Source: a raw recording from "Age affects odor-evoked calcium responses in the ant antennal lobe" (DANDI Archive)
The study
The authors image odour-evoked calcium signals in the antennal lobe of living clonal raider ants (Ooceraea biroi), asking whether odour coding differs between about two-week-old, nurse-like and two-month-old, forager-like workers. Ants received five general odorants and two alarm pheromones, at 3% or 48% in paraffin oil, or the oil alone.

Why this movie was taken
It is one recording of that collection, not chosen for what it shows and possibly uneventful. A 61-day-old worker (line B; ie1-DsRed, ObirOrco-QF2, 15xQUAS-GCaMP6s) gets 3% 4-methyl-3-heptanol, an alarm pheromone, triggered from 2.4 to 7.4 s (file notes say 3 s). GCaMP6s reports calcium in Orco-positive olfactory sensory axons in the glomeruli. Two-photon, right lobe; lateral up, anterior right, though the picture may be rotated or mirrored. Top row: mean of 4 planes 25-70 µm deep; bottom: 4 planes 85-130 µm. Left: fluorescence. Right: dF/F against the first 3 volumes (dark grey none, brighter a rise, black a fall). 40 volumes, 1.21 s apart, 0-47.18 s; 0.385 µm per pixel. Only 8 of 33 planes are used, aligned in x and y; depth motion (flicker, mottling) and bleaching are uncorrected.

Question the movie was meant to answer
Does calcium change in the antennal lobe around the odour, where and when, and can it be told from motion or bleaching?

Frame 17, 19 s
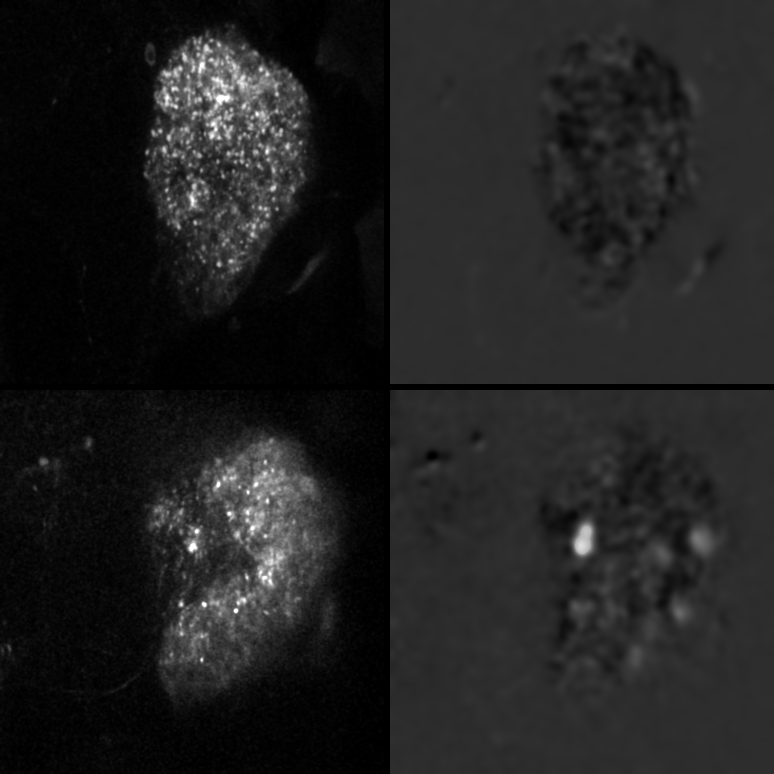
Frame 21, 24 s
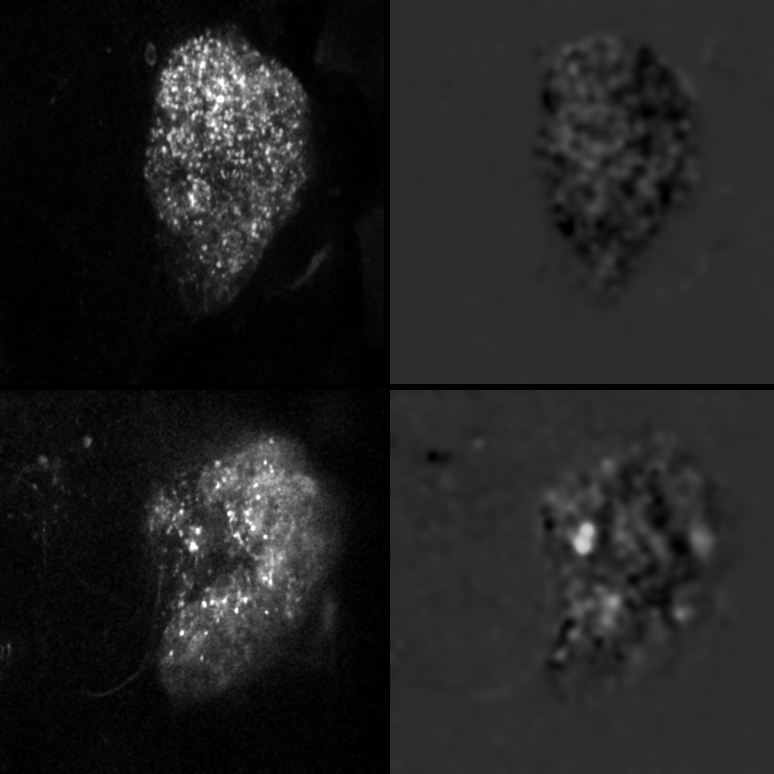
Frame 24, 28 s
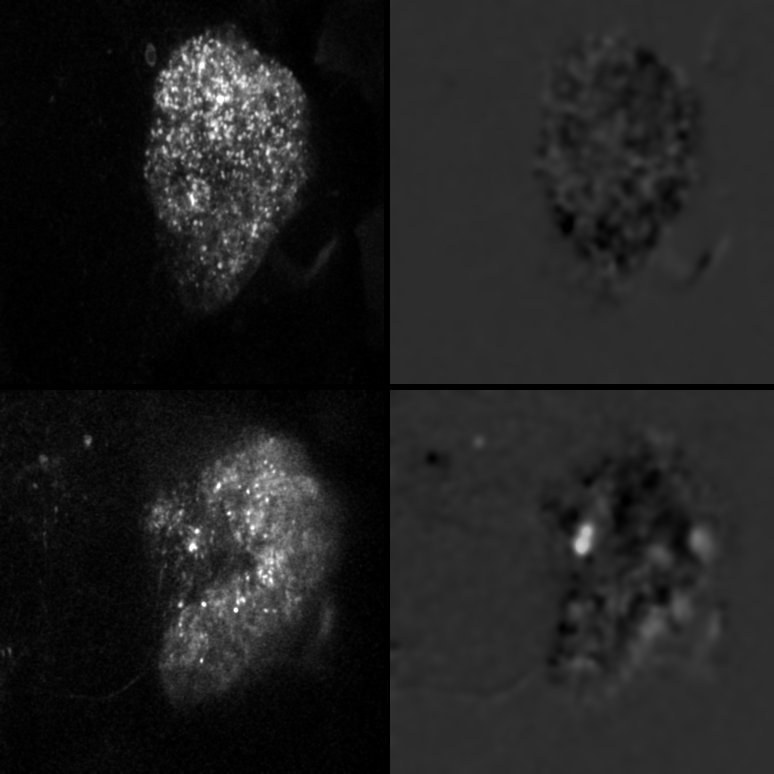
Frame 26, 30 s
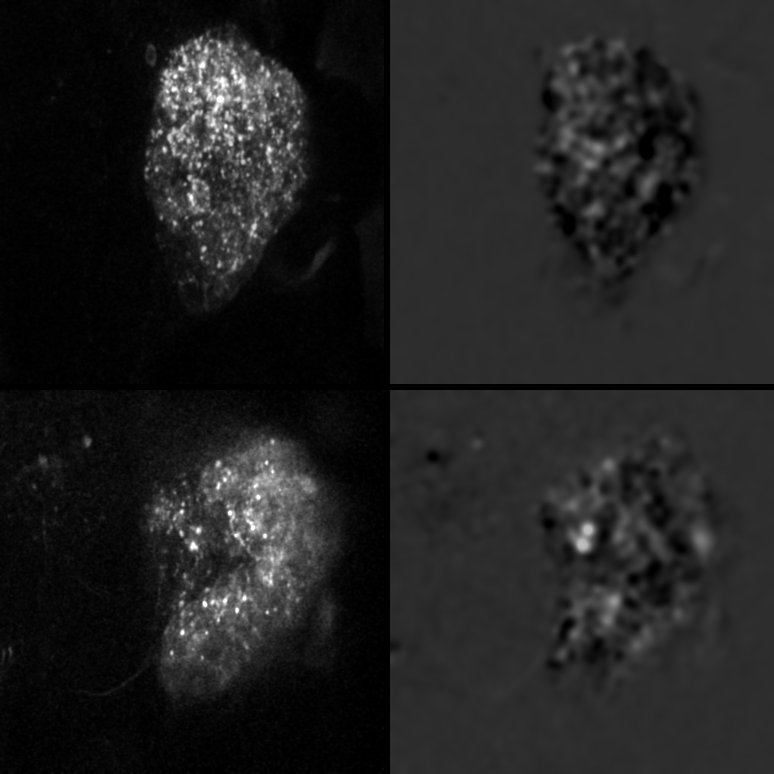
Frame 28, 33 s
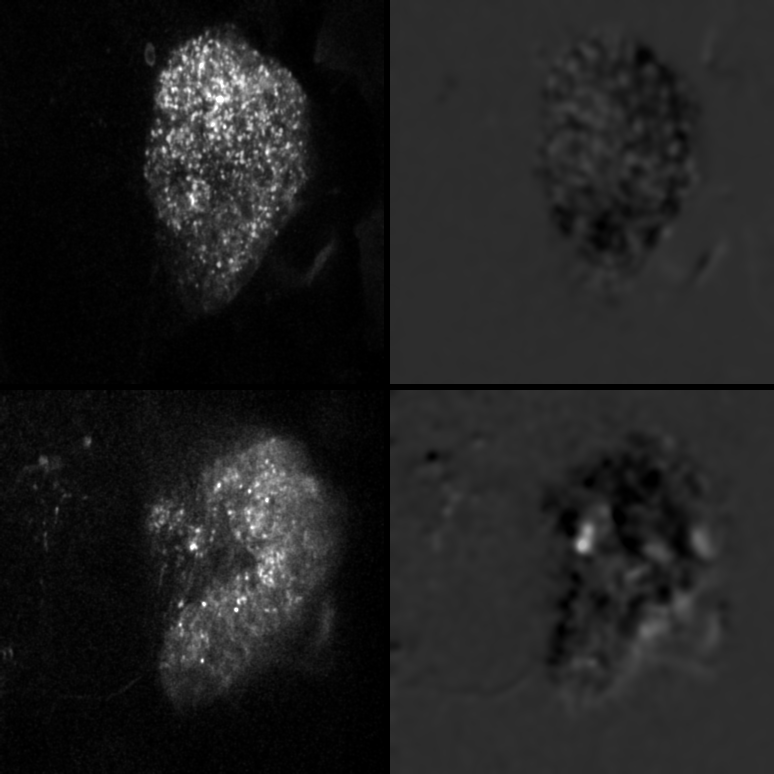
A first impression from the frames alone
Strong, isolated calcium transient that starts about 8 s after the trigger ends and decays over tens of seconds. Seen: puncta already present brighten in place from 16 s (almost no rise at 15 s), roughly double by 18-22 s, halve by 33 s and lie near 15-20% at the end. The rise climbs while the lobe holds much the same position (15-18 s). It is weaker at each return to a matching position (22, 28, 33 s; 36, 41, 47 s), so neither depth motion nor bleaching accounts for it. Established: GCaMP6s signals normally fade much faster once calcium drops. Inference: the axons fired for a long time with tapering rate, or cleared calcium slowly. Delayed or lingering odour, spontaneous firing, another sensory input or release from presynaptic inhibition could start it. It is the largest local signal in the movie and is not locked to the known trigger.

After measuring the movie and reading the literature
One tiny ant odour terminal lights up late
In the single trial available from one ant, a spot about 5 by 9 micrometres in its smell centre more than doubled in calcium-reporter brightness about 8 seconds after the odour trigger ended and faded over tens of seconds; movement is an unlikely cause, but whether the odour caused it is untested.

What is missing comes first. There is no repeat trial or oil trial of this ant, no odour record and no full-depth registration. The cause of the event therefore cannot be tested here.

What is seen is one spot in one trial. A few puncta over about 5 x 9 um, deep in the antennal lobe, brighten in place. Their fluorescence is flat until about 13 s, passes half-peak at 15.7 s, sits near 2.3 times baseline from 18 to 23 s, and falls to +0.73 at 33 s and +0.16 at 47 s. Display clipping makes the peak a lower bound.

Depth motion is the main hazard, because each panel averages four planes and 25 of 33 planes are absent; structure lying between planes could in principle enter. I compared each later frame with the earlier frame whose surrounding lobe looked most alike: 27 of 27 were raised above noise, though matches are poor in several of the last frames. Matching peak frames to late frames gave 1.56-1.70 times, 6 of 6. The same search found this one late rise in the whole movie, and its early version finds a visible odour response in another movie. No nearby loss could supply the gain. Two measurements speak the other way. Six pattern components alone fit 86% of the trace, against 12% for two and 23% for four; and the late search returns 10 rises in 3 of 5 other movies, some clearly with brain movement. I keep about 90% for a real calcium rise.

Two parts of the first reading need trimming. The event is less detached from the odour than stated: the authors measure peaks in frames 9-14, about 10-16 s, and one other place in this trial, the only one passing threshold, starts at 7-11 s. The lag behind such responses is about 5-6 s. Nor is a fade over tens of seconds special: a propionic acid response in another old ant holds to 18 s and is still raised at the end. Clearance, lingering odour and continued firing are not separated.

A late odour-trial response and spontaneous firing are about equally likely. Off and prolonged responses are common in Drosophila receptor axons, the nearest result I opened; spontaneous events are reported in pupae of this species (abstract). What remains new is one unreplicated example in an adult ant. The source text I read does not mention it, and its peak window covers only the first frame of the rise. The other two trials of this odour in this ant would settle whether it repeats.

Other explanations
1. Spontaneous or non-odour firing: about 45%, not separable from the trial-related reading. For: one spot, sharp onset unlocked from the trigger, no repeat. Against: ants were checked for constant fluorescence under oil before the session, which does not exclude rare events.
2. Depth motion or a neighbouring structure moving in: about 7%. For: the 6-component fit (86%), 10 late blobs in 3 of 5 other movies, and only 8 of 33 planes. Against: forward and reverse matching, fixed puncta, no comparable loss.
3. Damage or degeneration of a terminal: about 3%; the signal returns nearly to baseline.
4. Bleaching or display scaling as the cause of a rise: under 1%.
The slow fade is a separate matter (clearance, lingering odour or continued firing), untested. It is not unique: in rec_16041292 a propionic acid response rises at about 6 s, holds about 1.2 to 18 s and is still about 0.4 at the end, with a depth shift late in that movie.

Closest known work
Nearest opened: PMC5960692 (passages read). Same: calcium in receptor axons (Drosophila) with off and prolonged responses (medians 44% and 27%), some positive off responses after odour-driven inhibition. Differs: fly; most positive responses reached baseline within the 20 s recorded; here onset is about 8 s after the trigger ends and the fade lasts tens of seconds. What is left as new: one unreplicated example of this kind of timing in an adult ant.
PMC11265976 (opened; source). Same: preparation, reporter, age; slower decline of one response in old ants. Differs: 3-hexanone, identified glomerulus PGb, no late onset reported.
PMC13733831 (opened, abstract only). Same: spontaneous calcium events in O. biroi sensory neurons with GCaMP6s. Differs: developing pupae.
PMC2841603 (opened passages). Same: ant (Camponotus fellah) antennal lobe responses returning over several seconds, some peaking after offset. Differs: projection neurons, dye, 1 s odour, delays under a second.
PMC10299490 (search abstract only, not opened): honeybee glomerular links without stimulus; weak similarity.

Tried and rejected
- Motion as main cause: forward and reverse matching, puncta positions, nearby losses and top panel argue against it. The 6-component fit (86%) is the one result in its favour.
- A dip before the rise (-0.10 to -0.13 at 6-11 s) as inhibition before rebound: within pre-versus-pre noise of up to 0.18, not claimed.
- Late-onset search without depth matching: many blobs that flicker with depth; replaced.
- The 10 late blobs in other movies: those near (208,171) in rec_16037662 adjoin a bright fibre that shifts and changes length; those in rec_16041292 mostly accompany a lobe-wide depth shift near 25 s. I did not resolve the rest, including one in rec_16045483, so some may be real late signals or matching failures.
- Several weak odour-timed spots in this trial: only one passes threshold, so the earlier plural was narrowed.
- Sensitivity: the late test is blind to responses before 14.5 s by design; the early test finds the visible response in rec_16041292.

